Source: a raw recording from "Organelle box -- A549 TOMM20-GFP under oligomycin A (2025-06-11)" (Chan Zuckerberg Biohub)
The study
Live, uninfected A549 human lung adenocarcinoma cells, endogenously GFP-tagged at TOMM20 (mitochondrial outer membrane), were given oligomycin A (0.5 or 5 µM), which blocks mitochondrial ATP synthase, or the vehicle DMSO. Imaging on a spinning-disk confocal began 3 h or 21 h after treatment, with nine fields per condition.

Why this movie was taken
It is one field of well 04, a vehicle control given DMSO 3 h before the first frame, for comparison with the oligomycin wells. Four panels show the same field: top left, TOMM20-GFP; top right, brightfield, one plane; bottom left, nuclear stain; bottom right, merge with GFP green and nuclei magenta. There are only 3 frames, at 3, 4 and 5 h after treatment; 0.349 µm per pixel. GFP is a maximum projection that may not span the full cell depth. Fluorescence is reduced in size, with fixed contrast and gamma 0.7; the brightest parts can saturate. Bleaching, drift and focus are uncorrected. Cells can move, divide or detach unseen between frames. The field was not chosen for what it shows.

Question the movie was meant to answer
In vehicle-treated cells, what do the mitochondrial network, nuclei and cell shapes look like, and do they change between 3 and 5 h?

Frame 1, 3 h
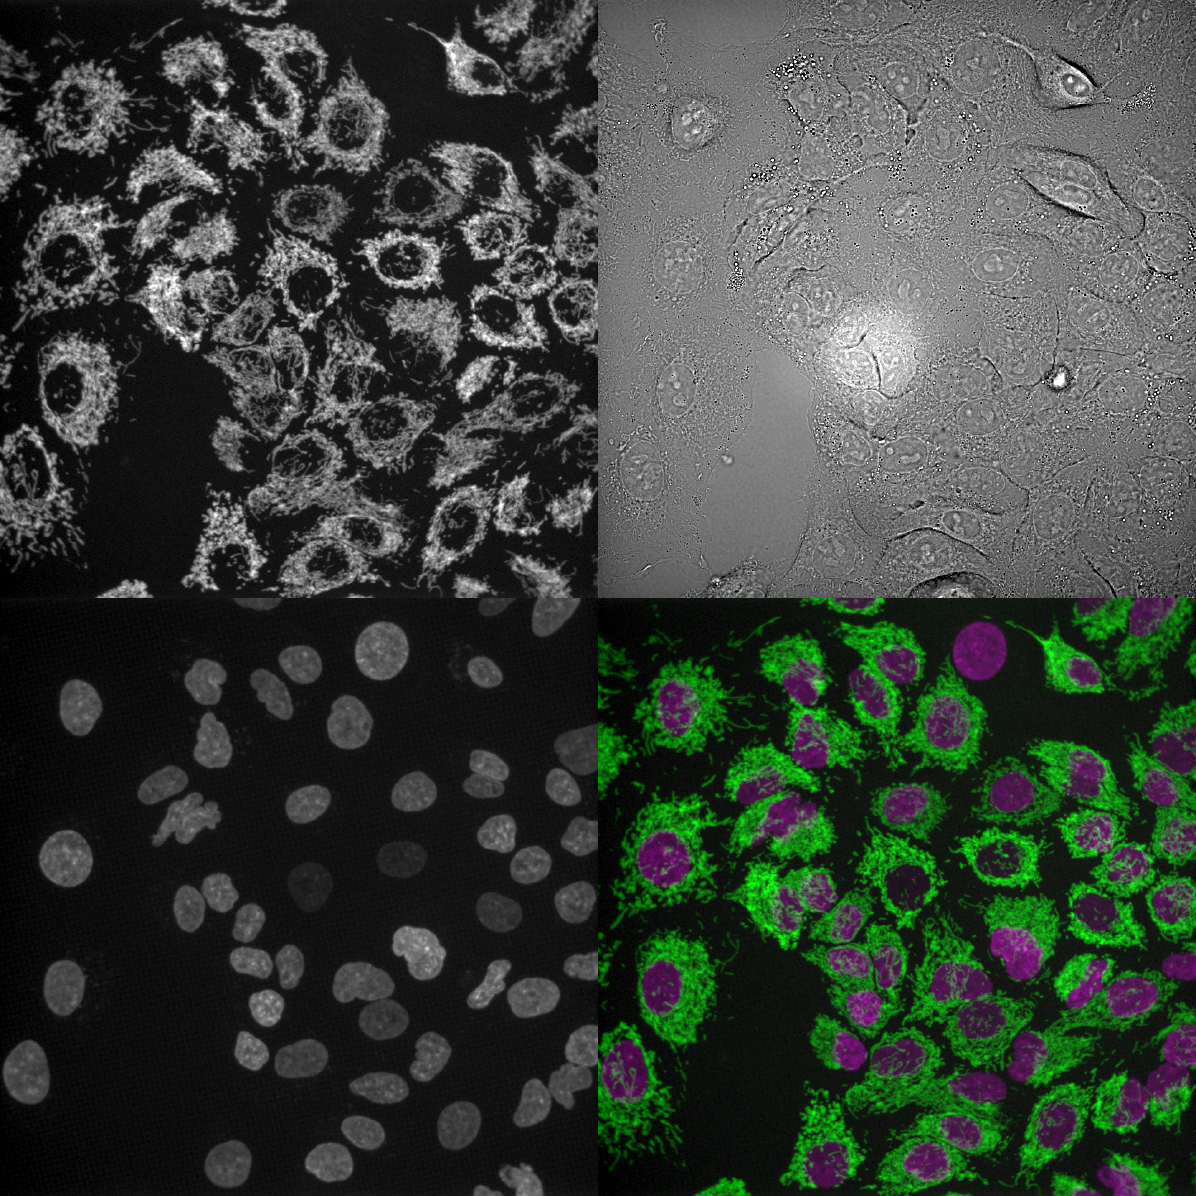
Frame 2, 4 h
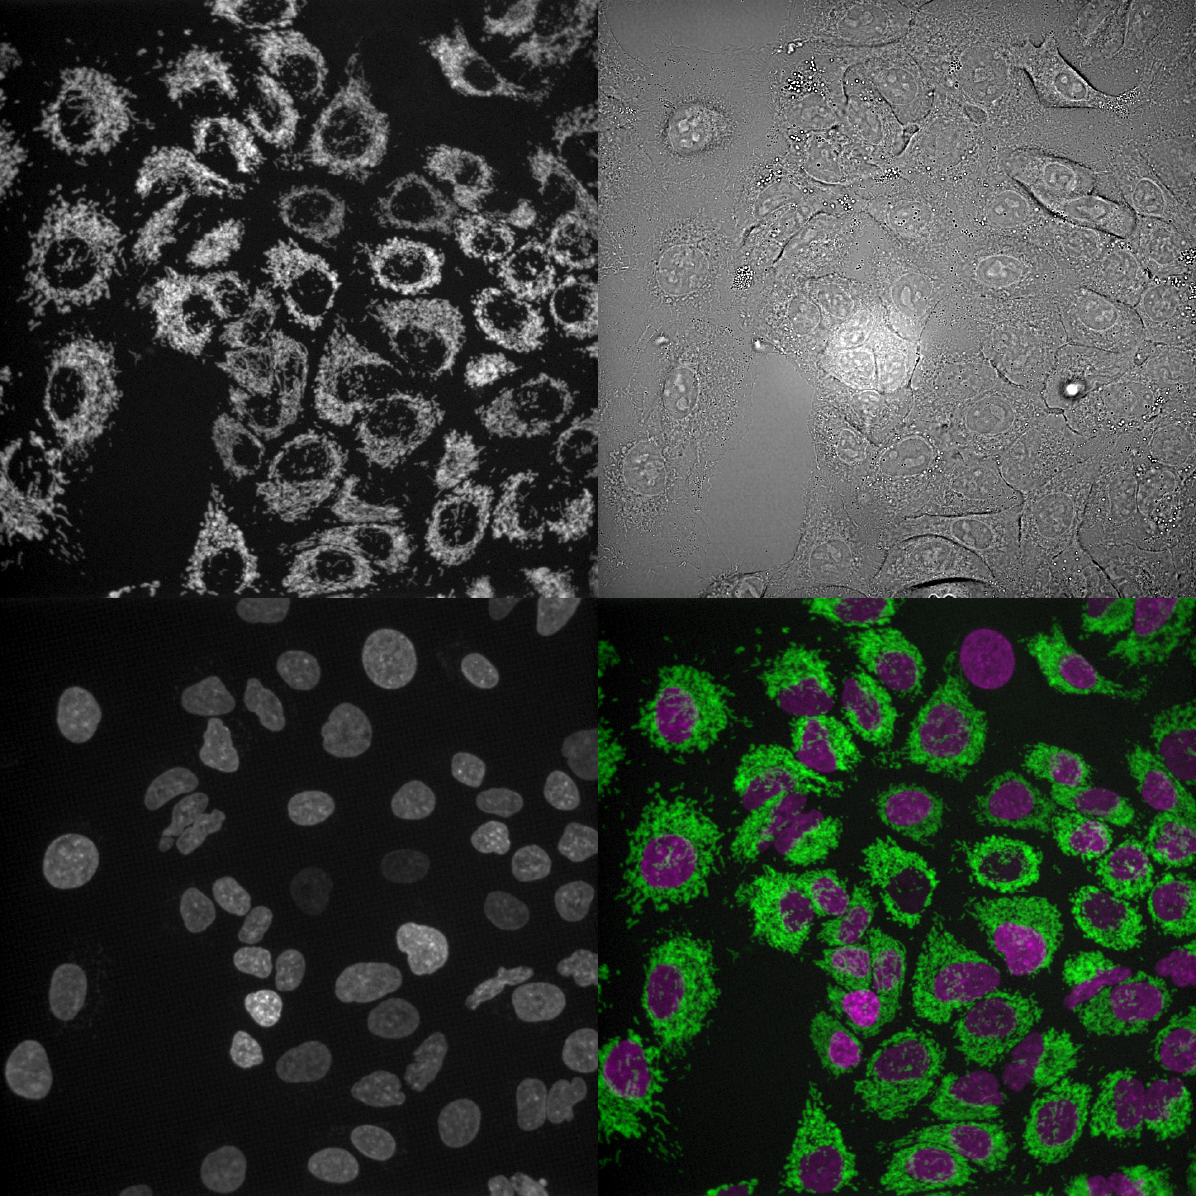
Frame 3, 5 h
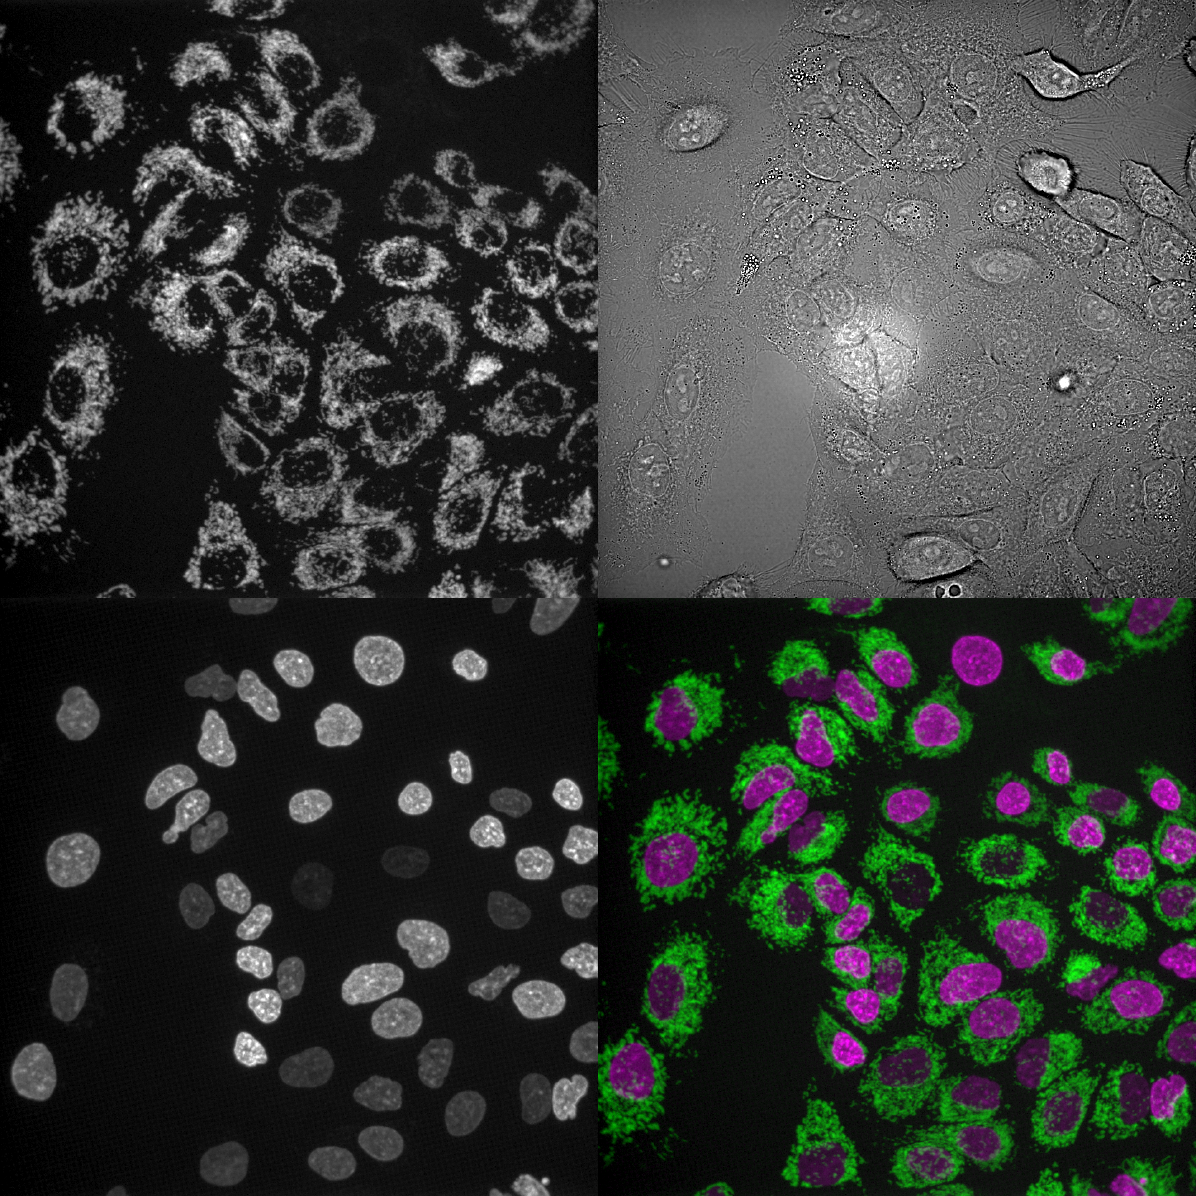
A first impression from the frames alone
Vehicle-treated nuclei split into dye-bright and dye-dim groups within one hour. Frames: staining is mostly steady from 3 to 4 h. At 5 h, 22 of 43 followed nuclei brighten about 1.6 to 2.9 times while direct neighbours hold steady or dim. The notes report that summed staining roughly doubles and most bright nuclei shrink by less than a tenth. Inference: bound dye rises, and the split looks like a threshold crossed cell by cell, such as a fall in efflux or a rise in membrane permeability after a third exposure. Compaction of fixed DNA should raise concentration more than the sum. Cell-cycle DNA content cannot double in so many cells in an hour. A drug-free well showing this could confound any nuclear-intensity readout in the oligomycin wells.

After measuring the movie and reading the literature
Half the control nuclei suddenly fill with dye
In vehicle-treated lung cancer cells photographed three times over two hours, about half of the tracked nuclei (54 of 103 in four fields) became clearly brighter with the DNA dye between the second and third pictures while their neighbours did not, perhaps because stressed cells stop keeping the dye out, a cause these movies cannot test.

What cannot be tested comes first. These movies hold no impermeant dye, efflux inhibitor, unexposed field or light-dose series, and three hourly frames. The only internal dose test, a corner imaged twice per round, is inconclusive (4/4 vs 17/35, p=0.11; 1/2 vs 12/20). Cause and mechanism are therefore inferred.

What is seen is firm. In the main field 22 of 42 tracked nuclei rise more than 1.5-fold in DNA-dye signal between 4 and 5 h, typically 2.2-fold, against none between 3 and 4 h. Cleaned tracks give 21/40, little altered by the cut-off. Background stays flat, and the overlapping field shows the same bright and dim nuclei. The projection is unspecified, so total dye and nuclear thickness are not measured; projection is unlikely to make neighbouring nuclei diverge twofold at constant outline.

Over four vehicle fields in two wells, 54/103 nuclei do this from frame 2 to 3 and 4/103 from frame 1 to 2. One field was treated 21 h earlier, so time since vehicle is not the driver. Outline area is unchanged in three fields but shrinks to 0.79 in the fourth, where compaction must contribute.

The best reading is that stressed cells lose net exclusion of the dye. Brightfield contrast rises strongly in 17/48 switchers and 1/39 stayers, though in none of the 21 h field. GFP falls in nearly all cells, which may partly be bleaching; it falls more in switchers in two fields but not in the other two. One vehicle cell stays in condensed mitosis from 4 to 5 h after prophase at 3 h, as stress would predict. Against a simple injury account, 18/48 switchers look unchanged, and early-bright cells are not damaged more often than late ones.

Why some cells resist is open. Dimmer cells tend to stay dim in three fields (AUC 0.75, 0.96, 0.92), which fits existing efflux differences, but not in the fourth (0.53). Nuclei of one class cluster, which could reflect shared ancestry or local stress. Unrecorded dye or medium handling before frame 3 could also explain the shared timing.

The nearest work opened shows that A549 cells vary in ABCG2-driven Hoechst efflux, by flow cytometry. What remains new is following the same vehicle cells through the change. Stimulated Hoechst entry without propidium uptake and light-induced mitotic delay are also known. There is no source paper, and the literature search was limited.

Practical point: in these vehicle fields nuclear intensity changes about twofold without drug, so it should not be read as a drug effect without matched-frame controls.

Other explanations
1. Exposure, focus, projection or display artefact: under 5%; neighbours differ, background flat, overlapping acquisition agrees.
2. Compaction or shrinkage alone: about 10%. Switcher area ratio is 1.01, 0.98 and 1.02 in three fields but 0.79 in 002000, where it contributes. In the 5 uM field mean rises while sum does not, so the measurement separates the two. Thickness unmeasured.
3. Existing efflux differences decide who stays dim: about 40% as contributor. For: frame-2 brightness predicts switching in main, 001002 and the 21 h field (AUC 0.75, 0.96, 0.92); dimmest nuclei switch 0/11 there; same-class neighbours cluster (p=0.054, 0.006, 0.006, 0.014). Against: 002000 has AUC 0.53 and 3/5 dimmest switch. Clustering could equally be local stress.
4. Dye equilibration, or dye/medium handling before frame 3: about 15%. The shared frame number across wells fits it, and efflux differences could split the cells. Staining protocol not recorded; not testable.
5. Calcium-triggered dye entry through channels: about 10%; untested.
6. DNA replication: under 1%; too fast, and the mitotic cell also brightens.
7. Time since vehicle: under 3%; 21 h field does the same.
These overlap; percentages do not sum to 100.

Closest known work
Nearest: PMC5113006 (opened, passages): same cell line, A549; cell-to-cell ABCG2 efflux shapes Hoechst 33342 staining, about 20% side population, dynamic membership. Differs: flow cytometry snapshots with an inhibitor. Left as new: the same tracked cells moving from dimmer to brighter within an hour in a vehicle control.
PMC7948979 (opened, passages): calcium-dependent Hoechst 33258 entry in a fraction of cervical cancer cells without propidium iodide uptake. Differs: agonist-triggered, other dye and cells.
PMC10620154 (opened, passages): imaging light, ROS, blebbing, prolonged mitosis. Differs: no dye jump in the passages read.
PMC11468280 (opened, passages): Hoechst and light toxicity concerns; safe at 4x and low dye, higher objectives not cleared. Differs: no single-cell jump in the passages read.
PMC3599614 (opened, part): hourly Hoechst imaging of neurons over 6 h, no toxicity. Differs: opposite outcome; area, not intensity.
PMC3196862 (opened, passages): staining conditions and dead cells alter side-population size. Differs: myeloma flow cytometry.
PMC6392149 (not opened, abstract): Hoechst photoconverts to green; wrong direction for a rise in this channel.

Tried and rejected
Global gain, focus and segmentation artefacts: rejected. Radial illumination: no difference in the fields tested; a vertical position bias exists in main (p=0.0036) and the 21 h field (p=0.0048), not in the other two vehicle fields, unexplained. Light dose by overlap corner: inconclusive. GFP skeleton length as fragmentation index: not monotonic in all fields, so fragmentation is by eye only. Sum as DNA content: rejected. Early-bright cells damaged first: not supported. In the first version the persistent mitotic figure cited was in an oligomycin well; it is replaced by a vehicle one. Oligomycin dose trend: dropped, one field per dose and per-field stain levels vary. The cut-off end of a check for the 0.5 uM field is not used.

